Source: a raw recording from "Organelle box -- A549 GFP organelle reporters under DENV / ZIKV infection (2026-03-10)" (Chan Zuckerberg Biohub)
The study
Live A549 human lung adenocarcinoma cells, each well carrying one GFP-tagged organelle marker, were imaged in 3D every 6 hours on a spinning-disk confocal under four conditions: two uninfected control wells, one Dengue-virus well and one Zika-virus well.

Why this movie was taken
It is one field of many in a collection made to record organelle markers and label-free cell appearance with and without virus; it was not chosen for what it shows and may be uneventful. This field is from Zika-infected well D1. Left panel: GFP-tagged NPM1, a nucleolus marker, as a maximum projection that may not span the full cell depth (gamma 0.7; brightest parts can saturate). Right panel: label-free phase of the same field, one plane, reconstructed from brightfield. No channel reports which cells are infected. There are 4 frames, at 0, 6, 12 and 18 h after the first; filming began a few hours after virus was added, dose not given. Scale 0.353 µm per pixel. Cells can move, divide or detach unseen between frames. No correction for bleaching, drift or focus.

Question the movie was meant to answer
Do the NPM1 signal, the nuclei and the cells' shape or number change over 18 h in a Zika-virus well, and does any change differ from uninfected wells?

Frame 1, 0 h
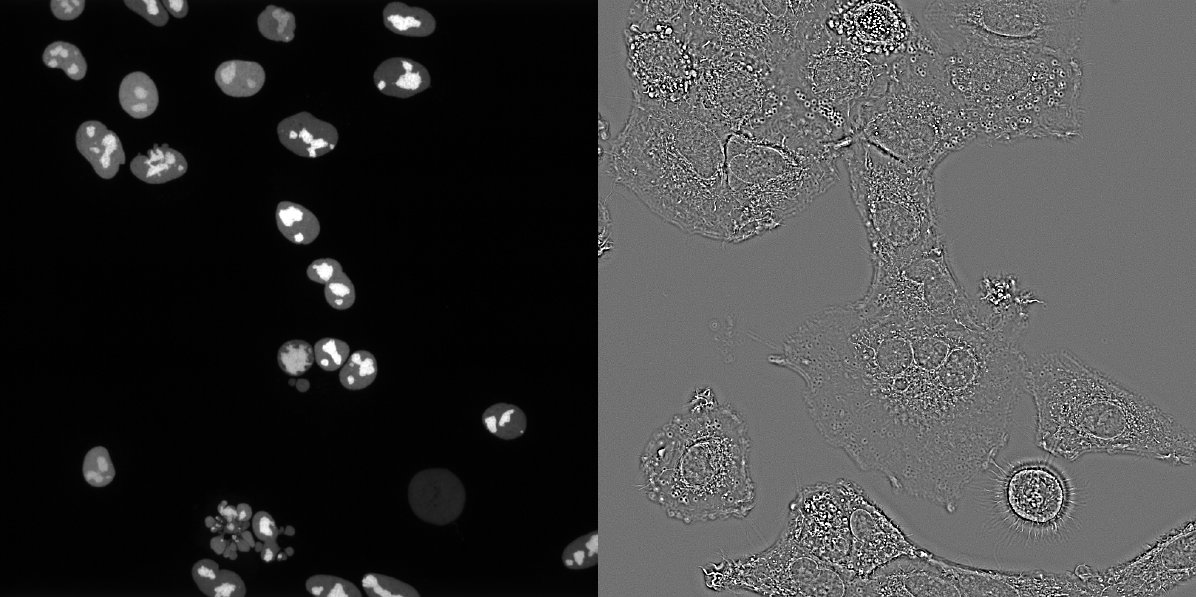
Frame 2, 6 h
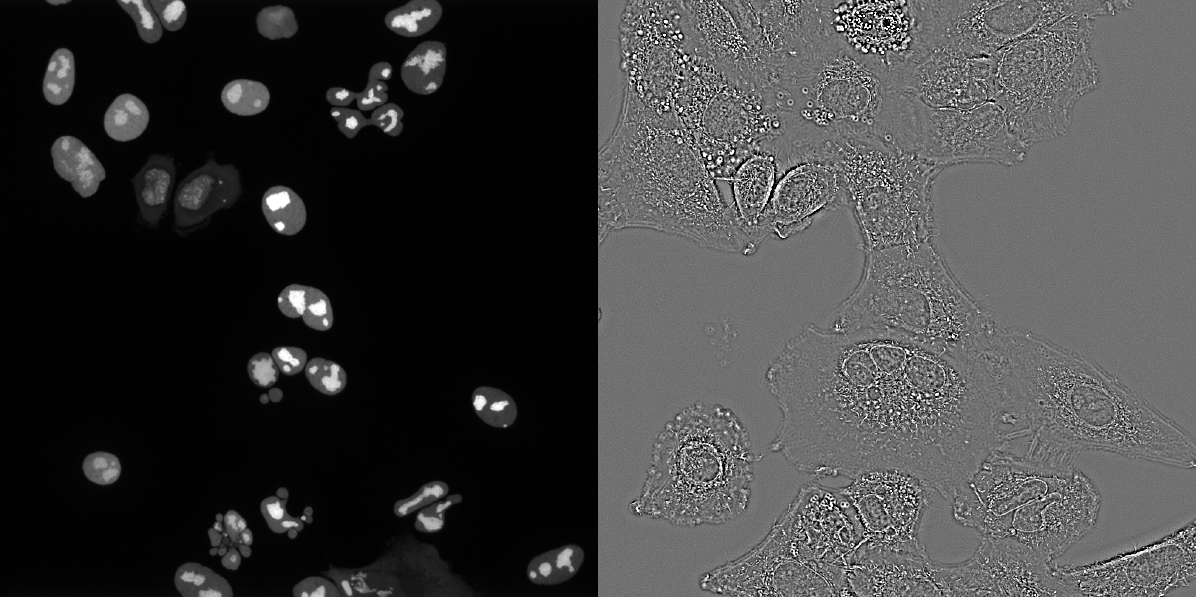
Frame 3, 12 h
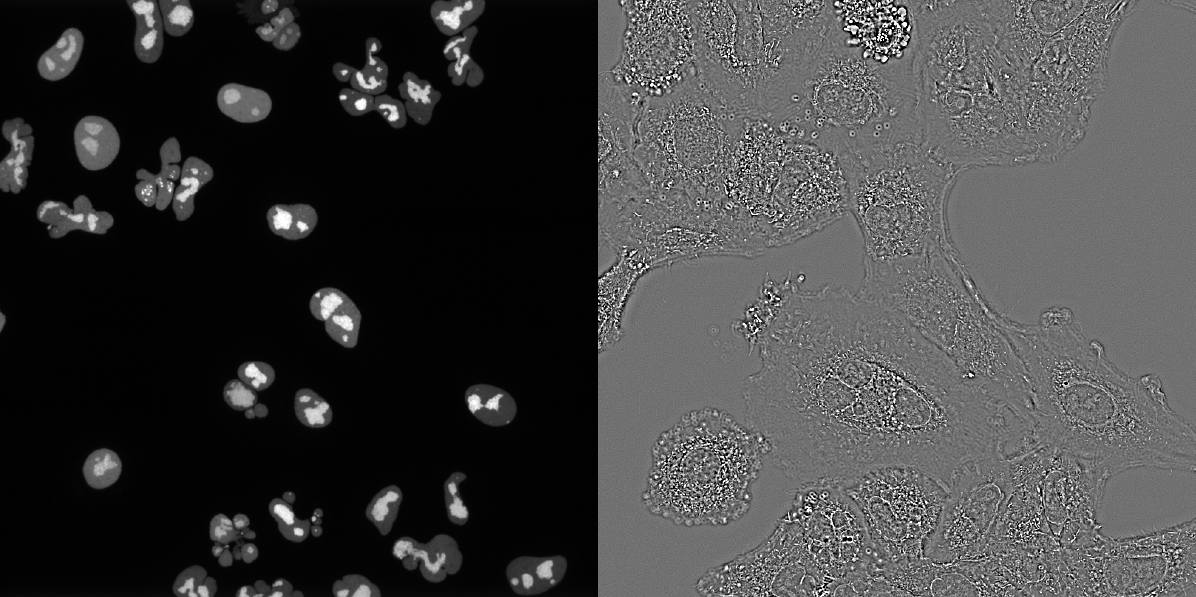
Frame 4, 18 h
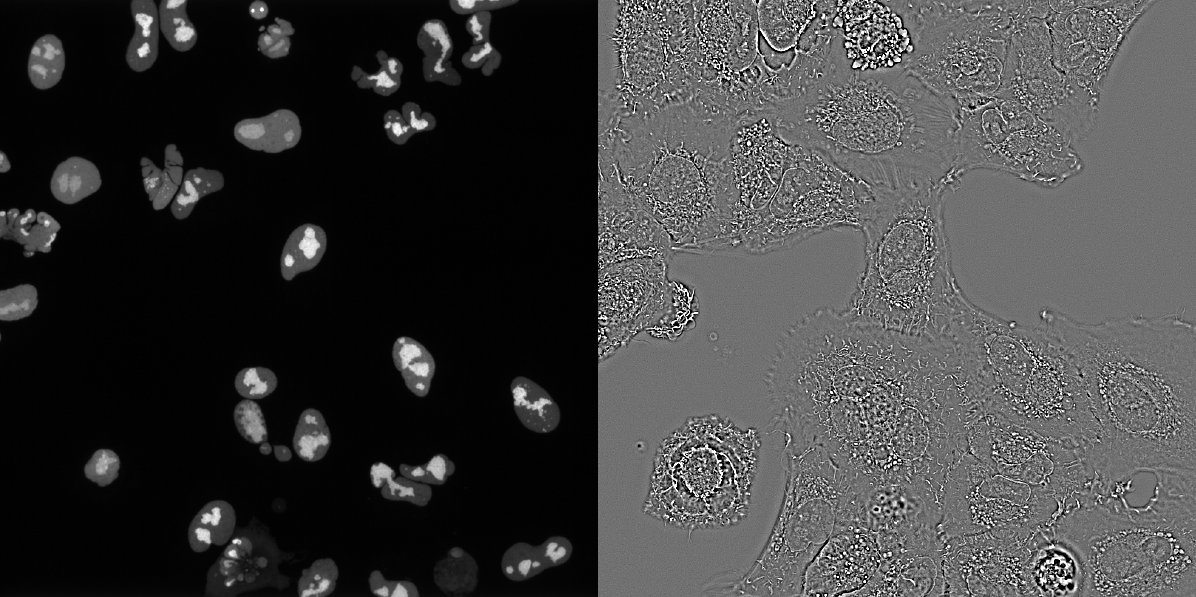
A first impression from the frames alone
Neighbouring, probably sister, nuclei reach opposite nucleolar states, and the specks in one fade between 12 and 18 h. Frames: at 6 h both probable daughters have similar granular nuclear NPM1 and cytoplasmic NPM1. By 12 h one has a ribbon-like nucleolus, while the other is split into lobes with bright specks in some and none in others. At 18 h the ribbon persists but the specks are fainter and the empty lobes remain empty. Inference: slow reassembly predicts growing foci, so fading suggests active loss of nucleolar assembly, such as blocked rRNA synthesis or a damaged envelope, perhaps on top of unequal rDNA inheritance. A local viral effect on one sister is possible but untested.

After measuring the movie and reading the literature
Nucleolus scatters in one of two sister cells
In a Zika-virus well, one of two probable sister cells shows its nucleolus protein as scattered bright specks that dim over six hours while its neighbour keeps a solid nucleolus, and in one other pair of nuclei from the same well solid nucleoli became scattered and dimmer.

First, what could not be tested: no channel marks infection, no z-stack is available, and the division fell between frames. So neither infection nor sisterhood is proved, and the cause is open.

After mitosis, NPM1 normally gathers in small foci that merge into a few compact nucleoli (established knowledge). This one pair starts so: at 6 h both cells have cytoplasmic NPM1 and nearly equal granular nuclei. At 12 h the right nucleus has a solid ribbon; the left is lobed, with specks in some lobes and none in others. By 18 h left specks lost 55% of peak brightness and about 45% of signal above nucleoplasm, the right about 20% of each. Matched nuclei are near constant, and blurring the 12 h image does not yield the many dim specks seen. Against this, both nuclei lost about a third of total projected signal, so a truncated projection could have contributed and is not excluded. Averaging or excerpting is unlikely to create the pattern, but 6 h gaps hide its course.

Is it active loss? The target cannot say, since the left nucleus was never seen with a solid nucleolus. One ZIKV_6 pair had solid nucleoli at 6 h, specks at 12 h and fainter specks at 18 h, with nucleoplasmic NPM1 rising at 12 h. If these are the same two nuclei, which their positions suggest, that is scattering after assembly.

How common is it? Losses over 45% of nucleolar excess occurred in 6 of 78 matched steps in three Zika fields and 0 of 47 in two uninfected fields. Some of the six stay compact or may be tracking swaps, the steps are not independent and there is one Zika well. Dengue gave only 5 usable steps. Six of six followed post-mitotic nuclei in controls were compact 6 h later, but so, mostly, were two of two in another ZIKV_6 pair. Virus specificity is therefore suggested, not shown.

The mechanism is inference. CDK inhibitors scatter NPM1-GFP into small non-merging globules, whereas CX-5461, a Pol I inhibitor, concentrates it (PMC10723795); the images look more like the former. Empty lobes may simply lack rDNA after a faulty division, and both may apply.

Zika-linked loss of nucleolar NPM1 is known in neural cells (PMC5709411). What remains as possibly new is the live order in one pair and the mistiming in another. The deciding test is a full z-stack with viral antigen, UBF/rDNA and nascent RNA, filmed every few minutes from mitosis.

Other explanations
1. Faulty mitotic exit with unequal NOR inheritance and failed reassembly on the left (0.3). For: post-mitotic at 6 h, left already cleft, empty lobes. Against: specks fade rather than grow; the ZIKV_6 pair scatters after having solid nucleoli. May coexist with the main explanation.
2. Projection depth or flattening (0.2). For: the projection may be truncated and both nuclei lose total signal. Against: left nucleoplasm barely changes (48 to 44) while specks halve; blur does not reproduce it. Not excluded without the stack.
3. Ordinary slow G1 reassembly (0.05). Six nuclei of three uninfected post-mitotic pairs that could be followed had compact nucleoli 6 h later (6 of 6). But the ZIKV_6 lower pair also reached mostly compact nucleoli (2 of 2), so a Zika well does not generally prevent reassembly.
4. Bleaching, saturation or display: rejected as sole cause.
5. Not sisters: possible; removes the sister claim only.
6. Virus acting locally on one sister: untestable here.

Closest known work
Nearest: PMC5709411 (opened, passages only). Zika infection and capsid disrupt nucleoli in neural progenitors and neurons; nucleolar NPM1 is reduced or lost in E-positive cells. Same: loss of nucleolar NPM1. Differs: fixed neural cells with an infection stain; passages read describe no tracked speck stage or sister comparison.
PMC10723795 (opened, passages only): live NPM1-GFP scatters into small round non-merging globules and nucleoplasm rises under CDK inhibition. Same: morphology. Differs: drug, RPE1, uninfected, total NPM1 not reduced.
PMC5180086 (abstract only): Zika causes mitotic abnormalities in neural progenitors.
PMC7354628 (abstract only): viral protease alters nucleoporins.
Left as possibly new: the live order solid nucleolus, specks, fading in a Zika well (one pair), and different timing in probable sisters (one pair).

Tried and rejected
Automated speckle detectors flag normal multi-nucleolus and post-mitotic nuclei in controls and the stricter form missed the target. The rule in a check (few thick bodies, at least 7 peaks) also misses the target. Once nuclei with cytoplasmic NPM1 (post-mitotic) are set aside it finds 1 nucleus in ZIKV_6 (of 71 objects), 1 in ZIKV_2 in two frames (of 44), 0 in main (of 83), 0 in DENV_0 (of 47) and 0 in the controls (of 59 and 66). Too few to claim virus specificity. Low-solidity nuclear objects were 41/111, 22/82, 12/55 (Zika), 13/51 (dengue), 3/61 and 3/66 (uninfected); these are repeated objects over frames, not independent nuclei. Proof of sisterhood or infection was rejected for lack of data.

